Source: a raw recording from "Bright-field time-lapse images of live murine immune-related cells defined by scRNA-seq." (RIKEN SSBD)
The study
Single live mouse cells were filmed in bright field, then isolated by an automated cell picker and profiled by single-cell RNA sequencing, which gave each cell its type. One set covers three cell lines (T cell, leukemia, hematopoietic progenitor); the other covers primary peripheral blood mononuclear cells (CD4+ T, CD8+ T and B cells).

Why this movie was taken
It is one of many single-cell recordings, collected to pair live images with a sequencing-defined type; it was not chosen for any event. The central cell is a primary B cell; any other cell in view is of unknown type. No treatment, stimulus or control is recorded; medium, temperature and substrate are unknown. Nikon Ti2-E, 20x objective, one focal plane, greyscale transmitted light: brightness is optical contrast and depends on focus, not a reporter. 30 frames, 1 min apart, 0 to 29 min, no printed clock or scale bar. The field is 32 x 32 µm (0.08 µm per pixel after 4x bicubic enlargement, so fine detail is limited), with fixed contrast and no frames dropped or averaged. The crop appears re-centred on the cell (inferred), so travel cannot be measured and surrounding objects may shift.

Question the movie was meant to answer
No movie-specific question is recorded; a neutral one is what, if anything, changes in this B cell's outline, size, internal texture and optical contrast over 29 min?

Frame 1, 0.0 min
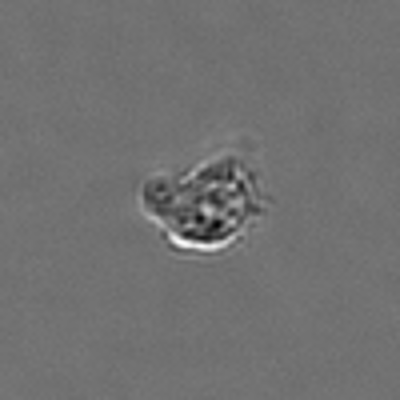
The subject is a primary mouse B cell, later identified by its transcriptome. A circulating B cell is normally a small sphere, mostly nucleus, with a thin rim of cytoplasm holding mitochondria and vesicles. Beneath its membrane lies an actomyosin cortex. Where cortical tension holds evenly the cell stays round; where actin polymerises against the membrane it pushes out a protrusion, and where the membrane detaches from the cortex, pressure inflates a bleb. In other lymphocytes, chemokine or adhesion signals polarise this machinery into a leading edge and a trailing uropod. No stimulus is recorded here, so the movie simply asks how stable this cell's shape and interior are over half an hour.

At the start the cell is not a resting sphere. It spans roughly 10 µm, with a main body of about 6–7 µm, which probably houses the nucleus, and a rounded lobe about 3 µm wide joined to it across a notch. The opposite side is angular and carries a short, thin projection. This asymmetry suggests an active or unevenly tensioned cortex, but one frame cannot say whether the lobe is a pseudopod, uropod, bleb or even an attached fragment. The coarse internal grains could be chromatin, organelles or vesicles; contrast here depends on focus, so viability remains open.

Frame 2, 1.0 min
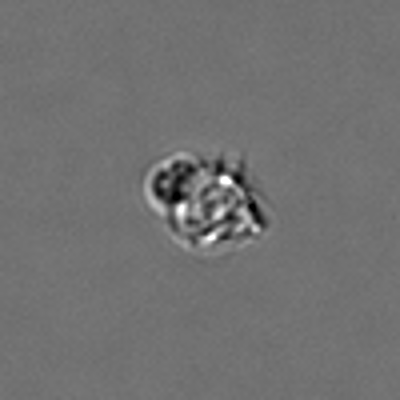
The B cell is actively reshaping. Within one minute its lobe has grown from about 3 to 4–5 µm across and rounded up, filling the former notch, while the whole cell still spans about 10 µm. This suggests that material shifted within the cell rather than that the cell swelled. Coarse dark grains now pack the lobe, so it probably holds cytoplasm and organelles. That weakens the attached-fragment reading and fits a pseudopod, or a bleb already filled by cytoplasmic flow, better than a fresh, clear bleb.

The opposite side has drawn into a straight edge about 5 µm long ending in a sharp corner, and short spikes about 1 µm long stand beside it. Taut cortex between local attachments could produce that edge, and the spikes may be microvilli, filopodia or retraction fibres.

Rolling of the cell could also re-present the lobe. The bright rim along the main body has faded, so height or focus changed too, and the altered internal texture cannot be read as nuclear remodelling.

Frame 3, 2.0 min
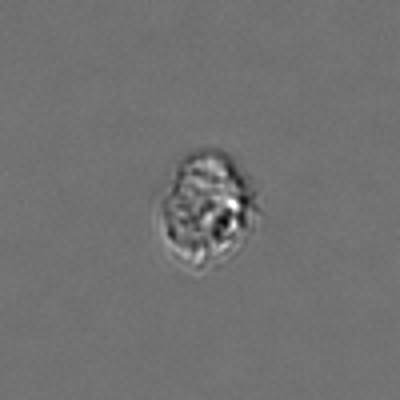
The B cell has become more compact and probably turned. Its lobe, spikes and pointed corner keep their order around the perimeter. The lobe, the spikes and the bright spot beside them all sit about 40–65° further round, while the corner has moved more, about 70–95°. That pattern fits a weakly held cell pivoting, by its own cortical forces or by fluid drift, better than separate remodelling at every site, although the extra shift at the corner means the cell also deformed as it turned. It makes the spikes likelier to be microvilli or short filopodia than retraction fibres fixed to the substrate.

The shape changed too. The bead-like lobe is now a broad cap about 4 µm wide, joined to the body by shallow shoulders, giving a pear about 9–10 µm long. The straight edge has relaxed and the corner has blunted. Cytoplasm may have flowed back as the constricting cortex loosened, although tilting could hide the neck. The lobe's dark grains have lost contrast, probably through a change in height, so organelle loss cannot be inferred.

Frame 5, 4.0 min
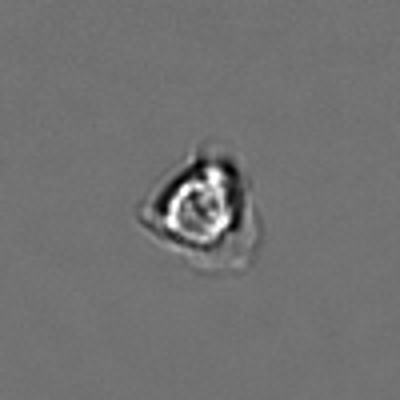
The B cell changes from a lobed body into a compact one with a thin, spread margin. By 3 min the broad cap has merged into a rounded outline about 8 µm across, with a short tuft of projections on the side opposite the earlier spikes. The cell may have turned again or formed new projections; one-minute sampling cannot tell.

By 4 min the cell has a roughly triangular outline, with a pointed corner and, on another side, a pale, nearly grain-free veil reaching about 2 µm beyond the body. Its thinness suggests a lamellipodium-like sheet, in which branched actin pushes the membrane outward and excludes organelles; a flattened bleb remains possible. The tapered corner may be under tension from an attachment, but the cell shifted about 8 µm against the faint background texture in each of the last two minutes, so any grip on the surface is brief or weak.

The body's strong rings could reflect rounding above the focal plane, so the inner ring, about 5 µm wide, cannot be taken as the nuclear envelope. Reshaping this fast suggests a living, active cortex, although one veil does not establish directed migration.

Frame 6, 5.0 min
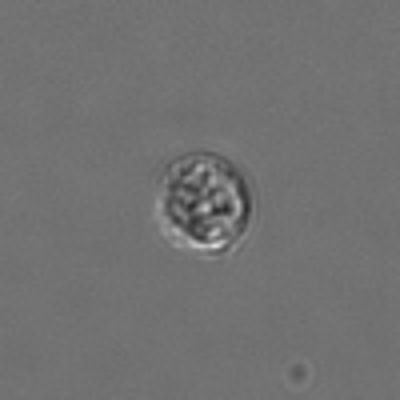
The B cell appears to have withdrawn its margin and rounded up. Within a minute the triangular outline with its corner and veil has become a smooth oval of about 7 by 8 µm. Branched actin at the veil probably disassembled while cortical myosin tension pulled the membrane back over the body. The cell also shifted about 11 µm against its surroundings in this minute, so any grip at the corner was weak and was released, and the veil now reads as a transient protrusion rather than the start of stable spreading. A pale crescent under 1 µm wide on one flank may be leftover membrane or thin cytoplasm.

The strong rings have given way to coarse, low-contrast grains, so the body probably now lies closer to focus. The grains could be chromatin clumps, mitochondria or vesicles; they do not show nuclear condensation or death.

Although outline and texture changed together, this is probably the same cell. The background moved past it in nearly the same direction and by a similar distance as in the two minutes before, as expected when one travelling cell is followed, and the particle of about 1.5 µm that newly appears has come into view on the side toward which the cell is moving.

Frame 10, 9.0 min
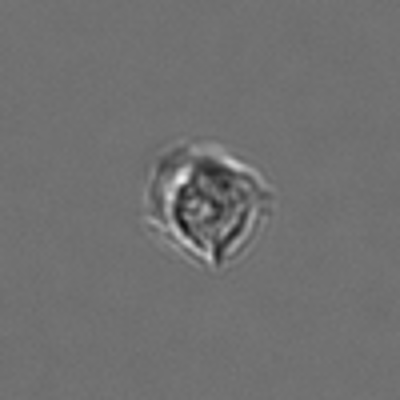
The B cell resumes vigorous shape change, so its rounding at 5 min was only a pause. At 6 min a bump about 2 µm wide appears on the oval; by 7 min the cell is angular, with clear margins around a granular core and a dark, pale-capped lobe beside its narrow end. At 8 min it has three lobes spanning about 10 µm. The roundest lobe has a smooth, grain-poor cap, fitting a bleb inflated by myosin-driven pressure or an early actin-filled pseudopod. By 9 min a pale veil about 2 µm wide covers that side, perhaps the flattened lobe, and the granular body tapers to a sharp point opposite, probably under contraction or a local attachment.

From 5 to 8 min the nearby particle and the background texture move past the cell together, by 9–13 µm per minute and mostly in one direction, so the cell itself is being displaced through its surroundings. Amoeboid crawling could contribute, but no front stays fixed from minute to minute, and round, unpolarised lymphocytes in sister recordings move the same general way at about 6–8 µm per minute. Shared passive drift therefore probably carries much of this movement.

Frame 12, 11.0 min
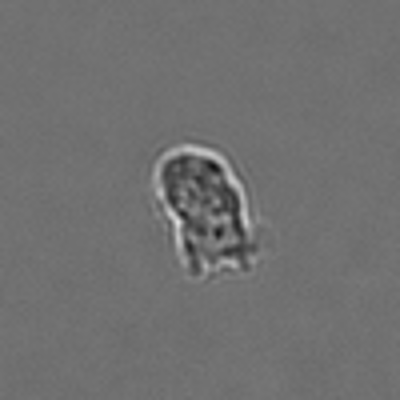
The B cell withdraws its veil and pointed corner, then elongates along one axis, its clearest front-back asymmetry so far. By 10 min it is a compact, lobed cell about 8 µm across, with two rounded bulges on the side the veil had occupied. The thin sheet may have gathered into these lobes as its actin disassembled and cortical tension rose, or they could be new blebs. Losing the sharp point within the same minute suggests any attachment there was brief.

By 11 min the cell is about 10–11 µm long. One end is smooth, rounded and densely granular, probably holding the nucleus; the other is narrower and paler, with two prongs 1–1.5 µm long at its corners and a short side spike. In crawling lymphocytes the nucleus often lies forward of a trailing uropod, so the prongs could be tail membrane. However, the cell is displaced 10–14 µm per minute against its background with the pronged end leading. Tethers holding the cell to the surface would be expected to trail, so ruffles at an advancing edge, or loose tail membrane not fixed to the surface, now seem likelier. Because drift may cause most of the displacement, front and rear stay unassigned.

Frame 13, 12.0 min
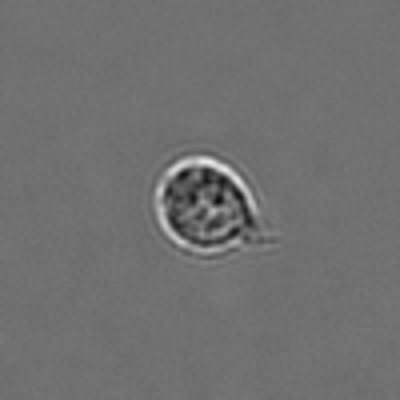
The B cell pulls its elongated body back into a near-sphere, leaving one thin tail. Within a minute it shortens from about 10–11 µm to a smooth body about 7 µm across, and both prongs and the pale, narrow end are gone. Myosin contraction throughout the cortex probably drew that cytoplasm back as the actin in the projections disassembled, although tipping onto its end could exaggerate the shortening.

The body tapers on one flank into a faint process about 2.5 µm long and under 1 µm wide, close to where the side spike stood. The spike may have been drawn out as the cell body retracted, leaving a strand of membrane; a newly grown filopodium is also possible. The process points roughly along the cell's displacement, about 8 µm in this minute, rather than behind it, which argues against a fibre anchored to the surface and dragging at the rear. It also leaves open whether the pronged end was a tail or an advancing ruffle. This second rounding, after that at 5 min, suggests polarity here is repeatedly lost, while the persistent coarse grains give no sign of death.

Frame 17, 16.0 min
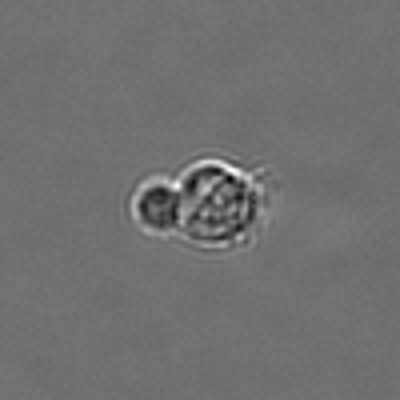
The B cell takes in its tail, stays compact for about two minutes, then pushes out a new lobe. By 13 min the tail is a short remnant beside a ruffled flank. By 14 min a tuft 1–2 µm long stands there, perhaps gathered tail membrane or new microvilli.

At 15 min the cell becomes angular and bulges broadly on one side. By 16 min the bulge is a round lobe 3–4 µm wide, joined by a pinched neck to a 6–7 µm body, with fine projections opposite. Myosin contraction probably drove cytoplasm through a weaker patch of cortex, while cortex at the neck resisted widening. The lobe's dark interior suggests it is already filled with cytoplasm; the larger nucleus probably stays behind.

This arrangement resembles 0 min, and emergence from the body argues against an attached fragment. It also qualifies my view that polarity is simply lost: a lobe-and-tuft axis can re-form. Unequal parts and earlier reversals make division unlikely; apoptotic blebbing is not excluded.

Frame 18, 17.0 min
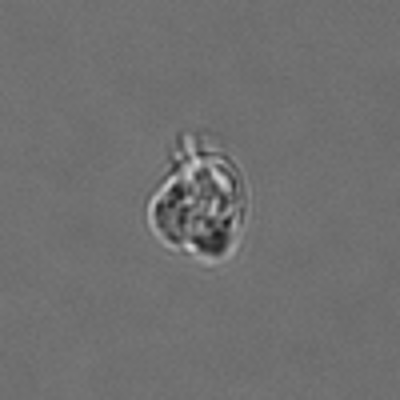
The B cell draws its lobe back into the body while apparently turning, keeping its lobe-and-tuft axis. The beaded outline about 10 µm long becomes a compact, heart-shaped cell of roughly 8 by 9 µm. A dark, broad-based bulge sits beside a cleft, and projections about 1.5–2 µm long, now gathered into a thicker stalk, stand on the far side. Bulge and tuft both lie about a quarter turn further round, and the bright spot once at the neck now marks the cleft, so pivoting explains this better than a new lobe forming. Retraction plus a fresh bulge remains possible.

The neck cortex probably relaxed, letting cytoplasm flow back under cortical tension, much as between 1 and 2 min. Re-absorption argues against a separating fragment or division and makes apoptotic blebbing less likely, without excluding it. The stalk may be bundled microvilli or a small uropod; a pale margin along one flank could be a thin actin-rich sheet or simply tilt.

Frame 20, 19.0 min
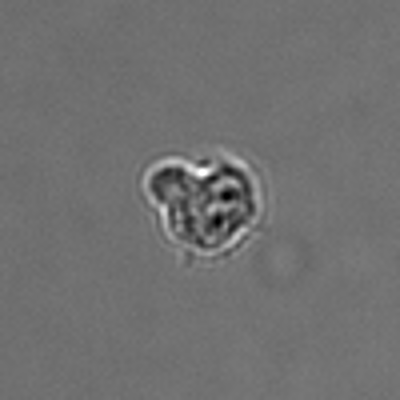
The B cell squares off, then pinches its broad bulge back into a distinct lobe, so the re-absorption at 17 min was partial or brief. At 18 min it has a dark, blunt lobe continuous with the body and a straight opposite edge ending in small flares, while the thick stalk is gone. By 19 min the lobe is about 3.5 µm wide on a 7–8 µm body, beside a deep notch. Cortical contraction probably tightened there and held cytoplasm in the lobe.

The lobe swings back around the cell by about 80° and then 60°, opposite in sense to the turn at 17 min, with the fine projections swinging the same way and remaining broadly opposite. One polarised cell pivoting to and fro fits this, although collapse of one lobe and growth of another is possible; a steady roll in one direction does not. The stalk's rapid loss favours bundled or folded membrane over a stable uropod.

Two compact dark spots now stand out in the body; they could be vesicles or chromatin clumps, but focus prevents a call. The faint out-of-focus ring beside the cell at 19 min is not the dark smudge at the far edge at 18 min: the background shifted about 18 µm in that minute, which would carry the smudge behind the cell and bring the ring in from outside the view. It is probably a passing object rather than a shed fragment.

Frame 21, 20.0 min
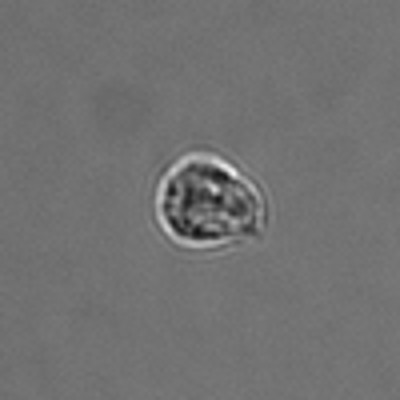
The B cell takes its pinched lobe back into the body, and the notch opens out within a minute, leaving a smooth teardrop about 8–9 µm long and 7–7.5 µm wide. The constricting cortex probably relaxed at the neck while tension over the lobe pushed its cytoplasm back, though a lobe rolled above or below the body could look the same. This second apparent re-absorption since 16 min again argues against a separating fragment or division.

The blunt end is evenly rounded and densely granular. The opposite end is paler, with a thin margin and a point about 1 µm long near one of the flares seen at 19 min. That flare may have gathered into a short tail or weak tether, so the lobe-and-projection axis may persist as a milder taper, without the further quarter turn expected from steady pivoting.

The two dark spots no longer stand out as a pair, which favours focus or moving vesicles over lasting chromatin condensation.

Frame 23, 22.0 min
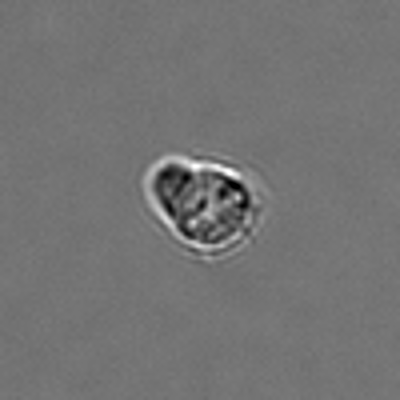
The B cell briefly rounds up, then rebuilds its lobe opposite the same rough patch of membrane. By 21 min the teardrop has become a near-sphere about 7.5–8 µm across, and its point has shrunk to a small fold on that flank. Even cortical tension probably drew the narrow end in, gathering its surplus membrane there. Losing the point this quickly fits a brief projection or a weak tether.

By 22 min a dark, blunt lobe about 3–4 µm wide extends the cell to 9–10 µm, with a shallow notch on one side. Fine projections fringe the end where the fold lay. Contraction nearer that end may have pushed cytoplasm through weaker cortex opposite, although actin-driven extension or a lobe rolling into view remains possible.

The axis keeps roughly its earlier direction, so rounding need not erase polarity; a lasting cortical difference, perhaps a uropod-like membrane patch, could explain this. Repeated lobe formation and re-absorption further weakens division or fragmentation, while the coarser internal contrast may only reflect focus.

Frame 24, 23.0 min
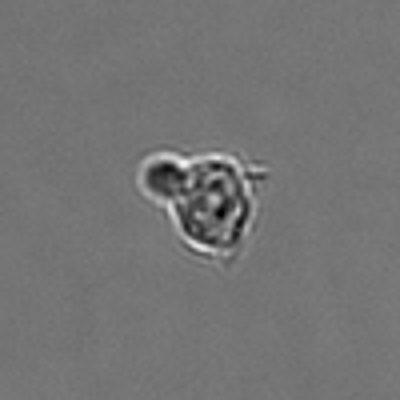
The B cell tightens the base of its blunt lobe, turning it within a minute into a round knob about 3–3.5 µm wide with notches on both sides. Actomyosin probably contracted as a collar at the base while pressure rounded the softer cortex beyond it, though further extension or a small tilt could also expose the neck. The lobe's interior now looks smoother and more evenly dark than the granular body, so it may hold mostly cytoplasm while the nucleus and larger organelles stay behind. Lobe height alone could blur such grains.

On the far side, the fine fringe has given way to a straighter flank with a thin process about 2 µm long at one end and a faint point at the other. Fringe membrane may have been drawn into short tethers or bundled microvilli at these corners.

The lobe keeps its direction from 22 min, so this is reshaping in place rather than the pivoting inferred earlier. It also repeats the 18–19 min sequence, blunt bulge then pinched lobe, which suggests a recurring contractile cycle.

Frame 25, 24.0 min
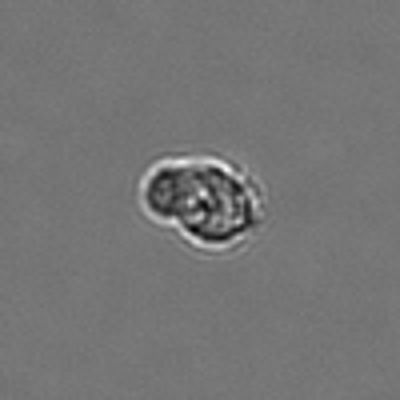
The B cell opens the neck of its lobe, on one flank more than the other, without drawing the lobe in. The notch on one side has smoothed into a continuous curve while the opposite notch persists, and the neck widens from about 3 to 4–4.5 µm. Overall length stays near 9.5–10 µm, but the lobe broadens and the body narrows. This suggests that the actomyosin collar loosened unevenly and body contents flowed into the lobe, although a slight roll could hide one notch.

The lobe's even darkness has given way to grains like those of the body, so organelles may now be entering it; a change in lobe height could also reveal them.

At the far end, the 2 µm process is gone and a pale fringe about 1 µm deep runs along the flank to a sharp corner. The process probably folded back into surplus membrane there. Lobe and fringe keep the same axis as at 22–23 min, supporting a polarity that outlasts each constriction, though crawling cannot be tested here.

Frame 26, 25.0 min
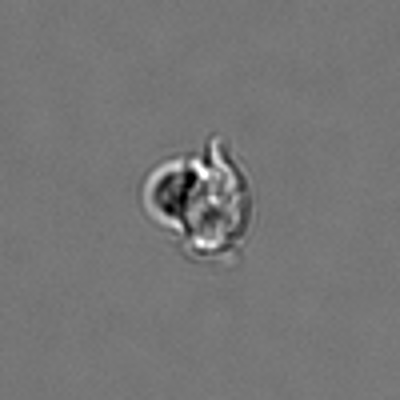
The B cell shortens along its lobe-to-fringe axis and splits into two optically distinct parts. The lobe keeps its direction but is now a dark cap about 3 µm deep and 4–5 µm across its base, against a paler body about 5 by 7 µm. Their edges have opposite contrast, so they probably lie at different heights: the body may have tilted or flattened while the lobe stayed rounded. The dark line between them could be a cortical fold or a re-tightened collar, but that height step alone could draw it, so it is not evidence of a division septum.

At one end of the far flank, the membrane now runs into a curved process about 2.5 µm long and 1 µm wide, with a fainter flare at the other end. The fringe may have been gathered into a ruffle seen edge-on, or a short tail. Its rapid appearance again suits surplus, actin-supported membrane better than a stable uropod. The 24 min flow of organelles into the lobe remains unconfirmed, because grain contrast changed throughout the cell.

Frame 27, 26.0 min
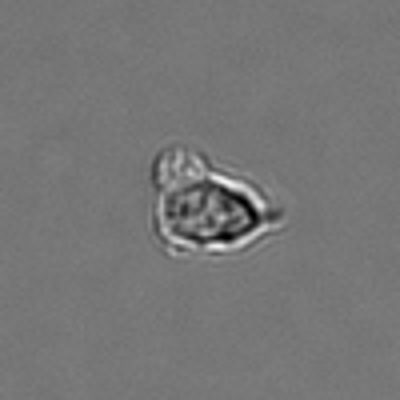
The B cell has probably pivoted and tipped, while its body lengthened into a teardrop. Lobe, process and flare keep their order around the outline but each lies roughly 40–85° further round in the same direction, the lobe least and the process most. A turn of the whole cell combined with some deformation explains this better than three separate rebuilds. Their optical contrast has also swapped: the lobe is now pale and the body dark-edged, supporting the height difference inferred at 25 min and making a division septum less likely still. Alternatively, contents flowed through the constriction, so the former dark cap became the larger part.

The body now measures about 8 by 5.5 µm, tapering to a tail about 1.5 µm long, probably the shortened curved process. Contraction or a weak attachment could produce the taper. The lobe, about 4 µm wide, carries fine streaks, perhaps actin-supported ruffles or surplus membrane folds rather than a smooth, pressure-inflated bleb. The pivoting that seemed to stop at 20–25 min may therefore be intermittent, with the polarity carried along.

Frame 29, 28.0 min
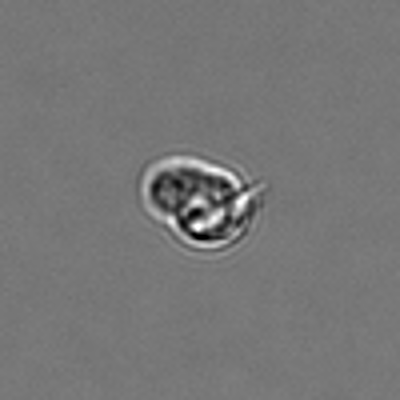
The B cell pinches out a narrow lobe, then opens the neck again into a broad, two-part body. At 27 min a grainy knob about 3.5 µm wide sits on a 7–8 µm body, with a forked tuft roughly opposite. By 28 min the tuft side carries one straight process reaching nearly 2 µm beyond the body, and the cell is about 9 µm long with only a shallow notch on one side. The collar may have relaxed and let cytoplasm flow into the lobe, now about 5 µm wide, though tilt could also merge the outlines.

Between 26 and 27 min the lobe moved over 90° around the cell while the tail side turned only about 20°; by 28 min the lobe lies 60–75° back the other way and the tail side has hardly moved. Whole-cell pivoting cannot explain this, which corrects my view that the polarity is simply carried along: the lobe probably collapsed and re-formed at softer patches of cortex, with the tail side more persistent.

The process runs back into a bright streak, fitting folded surplus membrane or an actin-supported ridge. The strong internal spots appeared within a minute and may reflect height, so they do not establish vacuoles or chromatin condensation.

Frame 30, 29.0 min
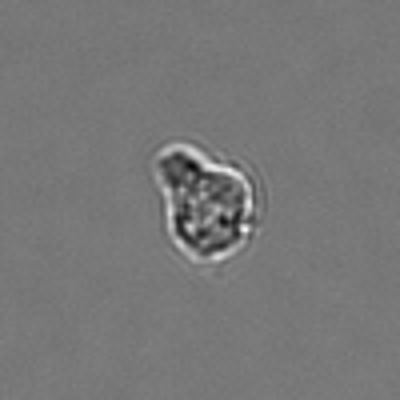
The B cell re-tightens behind its lobe and probably pivots. The broad 5 µm lobe becomes a blunt knob about 3.5 µm wide on a granular body 6.5–7 µm across, so cortical contraction probably pushed some lobe contents back into the body. Lobe and process site both lie about 25–50° further round in the same direction, which fits a turn of the whole cell better than regrowth. The axis can therefore be carried along, as well as re-form as inferred at 27 min.

The straight process has shrunk to a bright spot under 1 µm on the flank, probably folded membrane, although a process tipped end-on would look similar. The strong internal spots have largely given way to finer grains, favouring height over vacuoles or condensed chromatin.

Over 29 min, outline and contrast changed repeatedly without clear lasting growth, division or fragmentation. This suggests a viable, contractile cell with recurrent, labile polarity. Judged by the background passing it, the cell also moved roughly 300 µm in one general direction, about 12 µm per minute, but round lymphocytes in sister recordings drift the same way, so how much is crawling, and what triggers the reshaping, remain unknown.

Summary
This B cell's shape probably reflects a balance between actin that pushes the membrane outward and a myosin-tensed cortex that pulls it in; neither protein was labelled. The cell began as a granular body with a side lobe and fine projections (0–1 min), then compacted. Thin, nearly grain-free veils spread at 4 and 9 min, resembling lamellipodia, and were gone a minute later. The cell rounded at 5 min, stretched to 10–11 µm at 11 min, and rounded again at 12 min with one thin tail.

From 16 min a repeated pattern dominated: a blunt lobe bulged out, its base narrowed, and its neck reopened or the lobe merged with the body (pinched at 16, 19, 23, 27 and 29 min). Contraction probably squeezed cytoplasm through softer cortex, while tufts or short processes often stood roughly opposite. Some changes also fit whole-cell pivoting, to and fro rather than in one direction; at 26–28 min the lobe moved without the tail side. No clear division, lasting fragmentation or death appeared. The background moved past the cell coherently, which supports one cell having been followed throughout.

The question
The movie answers partly. Outline clearly changed: lobed at 0 min, veiled and pointed at 9, heart-shaped with a stalk at 17, two-part at 24 and knobbed at 29. Two of three sister B-cell recordings show cells that stay nearly spherical, so this is neither a general B-cell behaviour nor an effect of imaging alone. Projected length varied between about 7 and 11 µm, returning to about 9–10 µm by the end, so no lasting growth is evident; volume cannot be measured from one plane. Internal texture and contrast changed too, with strong rings at 4 min, coarse grains at 5, and dark or pale lobes at 25–26, but height and focus could explain much of this, and grains also shift from frame to frame in a round sister cell. Chromatin or organelle remodelling therefore stays unresolved. One-minute sampling and possible pivoting blur individual transitions. Relative to faint background texture the cell moved about 6–18 µm per minute, roughly 300 µm in one general direction. Five sister lymphocytes, round ones included, moved the same way at averages of 3–8 µm per minute, so much of this is probably shared drift and crawling is unproven.

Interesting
1. The late lobe pinches recur every 2–4 min. They could reflect a cortical contractile oscillation; actomyosin oscillates spontaneously in many other systems [PMC5865161]. The recurrence is moderately convincing; a true rhythm is uncertain with so few cycles and possible rolling. Film every few seconds in three dimensions with actin and myosin reporters, then inhibit myosin II or ROCK.

2. Lobes mostly face back along the cell's displacement, while tufts, tails and prongs mostly face forward (for example at 11–12, 16 and 22–24 min), and this orientation returns after the cell rounds. The lobe could be a knob-like rear of a crawling cell, or the cell could be passively aligned: T cells on ICAM-1 are thought to be steered under flow by a raised uropod acting as a wind vane [PMC10651737]. Confidence is low to moderate, because the heading varied little, successive frames are not independent and at 17 and 27 min the lobe left this axis. Label ERM proteins and CD44, and image with flow stopped or reversed.

3. Thin veils appear at 4 and 9 min, whereas blunt lobes dominate from 16 min. The cell may have shifted from actin-sheet spreading to contractile protrusion; in primary T cells, lowering Arp3 replaces lamellipodia with balloon-like blebs [PMC7028084]. Confidence is low in one cell. Compare adhesive and passivated surfaces, add an Arp2/3 inhibitor, and image cell–surface contact while tracking travel in the uncropped recording.

